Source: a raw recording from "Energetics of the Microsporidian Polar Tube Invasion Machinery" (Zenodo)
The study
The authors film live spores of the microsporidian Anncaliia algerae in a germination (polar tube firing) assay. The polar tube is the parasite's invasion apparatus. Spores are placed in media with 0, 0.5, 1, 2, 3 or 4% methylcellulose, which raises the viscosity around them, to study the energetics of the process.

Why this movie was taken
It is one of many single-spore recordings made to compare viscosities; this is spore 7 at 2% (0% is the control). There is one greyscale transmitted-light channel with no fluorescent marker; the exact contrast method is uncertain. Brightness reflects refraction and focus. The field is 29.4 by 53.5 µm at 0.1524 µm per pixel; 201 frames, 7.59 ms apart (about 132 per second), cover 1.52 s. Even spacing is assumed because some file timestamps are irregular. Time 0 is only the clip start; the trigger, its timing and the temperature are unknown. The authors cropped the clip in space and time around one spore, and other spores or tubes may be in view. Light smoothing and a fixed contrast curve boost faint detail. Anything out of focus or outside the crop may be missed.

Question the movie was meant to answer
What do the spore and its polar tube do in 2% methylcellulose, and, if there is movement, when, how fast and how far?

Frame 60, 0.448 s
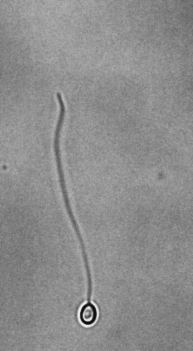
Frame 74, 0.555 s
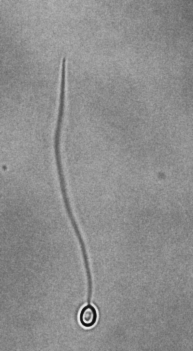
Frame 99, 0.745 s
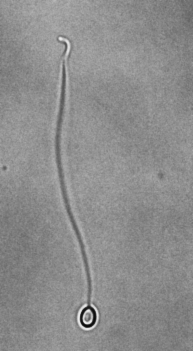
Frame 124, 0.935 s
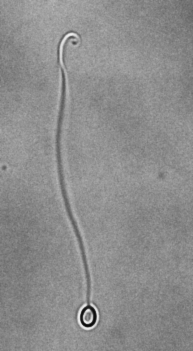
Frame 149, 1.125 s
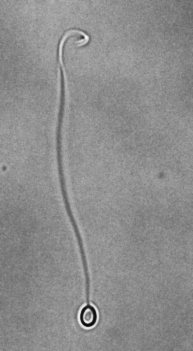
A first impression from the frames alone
The terminal hook flips to its mirror image within about 0.15 s while the shaft stays put. Seen: at 0.737-0.745 s the hook bulges to one side of the shaft and opens to the other. At 0.775-0.821 s it looks like a nearly straight limb with a folded end. By 0.912 s it forms a curl of opposite sense. The older shaft barely moves. Inference: the hook may rotate about the long axis of the tube, as an everting tube that unwinds from a coil could do by releasing twist. A straight limb between two mirror-image hooks is what a rotating planar hook would project. The alternative is that the first bend straightens while new tube is laid down with opposite curvature. The notes describe the fold but not this reversal of handedness. Torsion during eversion would be another place for energy to be dissipated.

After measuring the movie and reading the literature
Tip of microsporidian tube swings after emerging
In 5 of 6 movies measured, the last few micrometres of a parasite's infection tube moved sideways by more than a micrometre after emerging while the rest of the tube held still, and in the movie examined here this swung the hooked end from one side to the other in about a fifth of a second.

A microsporidian polar tube turns inside out as it fires, so only its tip should move while tube already laid down stays where it is. That holds for the long shaft but not for the last few micrometres. What drives the movement was not tested: twist would need a label on the tube or volumetric imaging.

The reported event is real. In this 2% methylcellulose spore the end limb bulges right with its tip to the left at frames 92-100, then bulges left and curls right by frames 116-124. The limb moves left by 0.7-1.1 um, at 6-8 um/s at first and then slowing. The shaft 2-4 um behind the kink moves by about 0.1 um or less, and next to the kink by about 0.2 um. No frames are duplicated.

Emerged terminal tube moved sideways by more than 1 um in 5 of 6 movies, including a 0% control, with shaft motion of 0.15 um or less. The sixth, 2% spore 4, is not established: 0.5-0.6 um on poor tracks against 0.3 um for its shaft. A left-right reversal of the hook is narrower: 3 of 6, judged by eye.

The first reader proposed rotation about the tube's long axis, or else a static first bend with opposite curvature in new tube. The second fails as a complete account, because emerged tube moves. The first, as a rigid planar hook about the shaft, predicts held-out limb positions with 0.63-0.93 pixel error, against 0.18 for a free shape plus one swinging mode. A tilted axis reaches 0.24, so a turn mixed with bending remains possible. The position data alone also fit a planar elastic whip; only tip contrast argues for depth. The tip goes from bright at right, to bright at left, to dark as it crosses back, then bright in a right-hand hook. I favour a flexible, non-planar end swinging about the kink during eversion. The mirror image is then a projection effect, not a proven reversal of handedness. The depth sign is uncalibrated, and slow lengthening is mixed into the displacements.

The nearest paper opened, Jaroenlak 2020, describes a wavy tube ending in a hook. The energetics paper states that the ejected tube's shape remains static between frames. What is left as new is measured movement of the emerged end: a modest local exception that does not challenge eversion. Its energetic weight was not estimated. The end's distinct proteins might underlie a softer tip; that link is inference.

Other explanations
1. Rigid planar hook turning about the shaft axis by twist release (first reader). For: tip and limb have opposite contrast at mid-swing; constant circulation sense. Against: residual 0.75-0.80 px with the axis at the shaft column (x = 63-65; 0.55 at x = 62), against 0.15 px for a free mean shape plus one mode. The free model has more parameters, so it was repeated on held-out points: 0.87-0.93 px (x = 63-65) and 0.63 (x = 62), against 0.18. An axis tilted about 20 degrees from the shaft reaches 0.21 in fit and 0.24 held out (its axis had been fitted on all points), so a tilted-axis turn is not excluded. Strict version 0.07; some torsion within the preferred explanation about 0.25.
2. First bend stays in place, opposite bend only in new tube. Against: emerged tube moves in 5 of 6 movies. Sole explanation 0.07; new length contributes after f124.
3. Planar elastic whip or straightening of fresh tube driven by tip thrust and slowed by drag. For: one displacement mode (99.5% of variance), decaying speed; an earlier tip hook in this movie (f46-57) largely straightens by f72-78. The position data alone do not separate this from the preferred explanation; only the depth cue does. 0.23.
4. Drift, focus, splice or flow. Shaft, speck and static regions hold still. 0.03.

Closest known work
Nearest: PMC7526891 (Jaroenlak 2020, opened). A. algerae tube wavy on emergence, end curved into a hook after full extension, wave amplitude falls as cargo emerges, right-handed coil in the spore. Same: hook, non-rigid tube. What is left as new: measured sideways motion of emerged terminal tube during eversion, before the cargo-stage straightening, and its projected side reversal.
PMC10942582 (opened): says the ejected shape stays static; differs for the terminal segment.
PMC10468886 (review, opened): J-shaped terminal hook, citing Takvorian 2020, which the search did not return. Static.
PMC10229552 (opened): PTP3 absent from, and PTP4 and PTP7 restricted to, the terminal end. No mechanics.
PMC10381864 (review, opened): flexibility is a feature of the tube, no detail.
PMC10931468 (opened): ultrastructure; keyword hits show no swing.
PMC9205923 (nematocyst, opened): everting tubule untwists and relaxes; kin to the torsion idea, different organism.
PMC7805729 (everting robots, abstract only).

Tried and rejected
- First row tracker lost the limb in several frames; replaced by temporal tracking from f103.
- First track of 2% spore 5 locked on to a spore edge and gave a false 0.0 um; rerun with the spore outside the search range gave 1.22 um.
- 3% spore 2 at row 270, between shaft and hook, moves only 0.46 um and is blurred.
- 2% spore 4 tracks are disturbed by the curl and cargo; not counted.
- Arc-length curvature tracing was not attempted: the tip defocuses and folds at f104-114.
- Tip points were hand-marked. Row or column tracking follows fixed image lines, not material.
- 0% spore 2 and 0.5% spore 1 were not opened.
- Projection can make a mirror image without any reversal of handedness, and that is the favoured reading. Projection, smoothing and the contrast curve cannot by themselves make the limb move about 1 um while the shaft holds still. Cropping hides neither end in the main clip; the author-chosen clips are not a random sample.

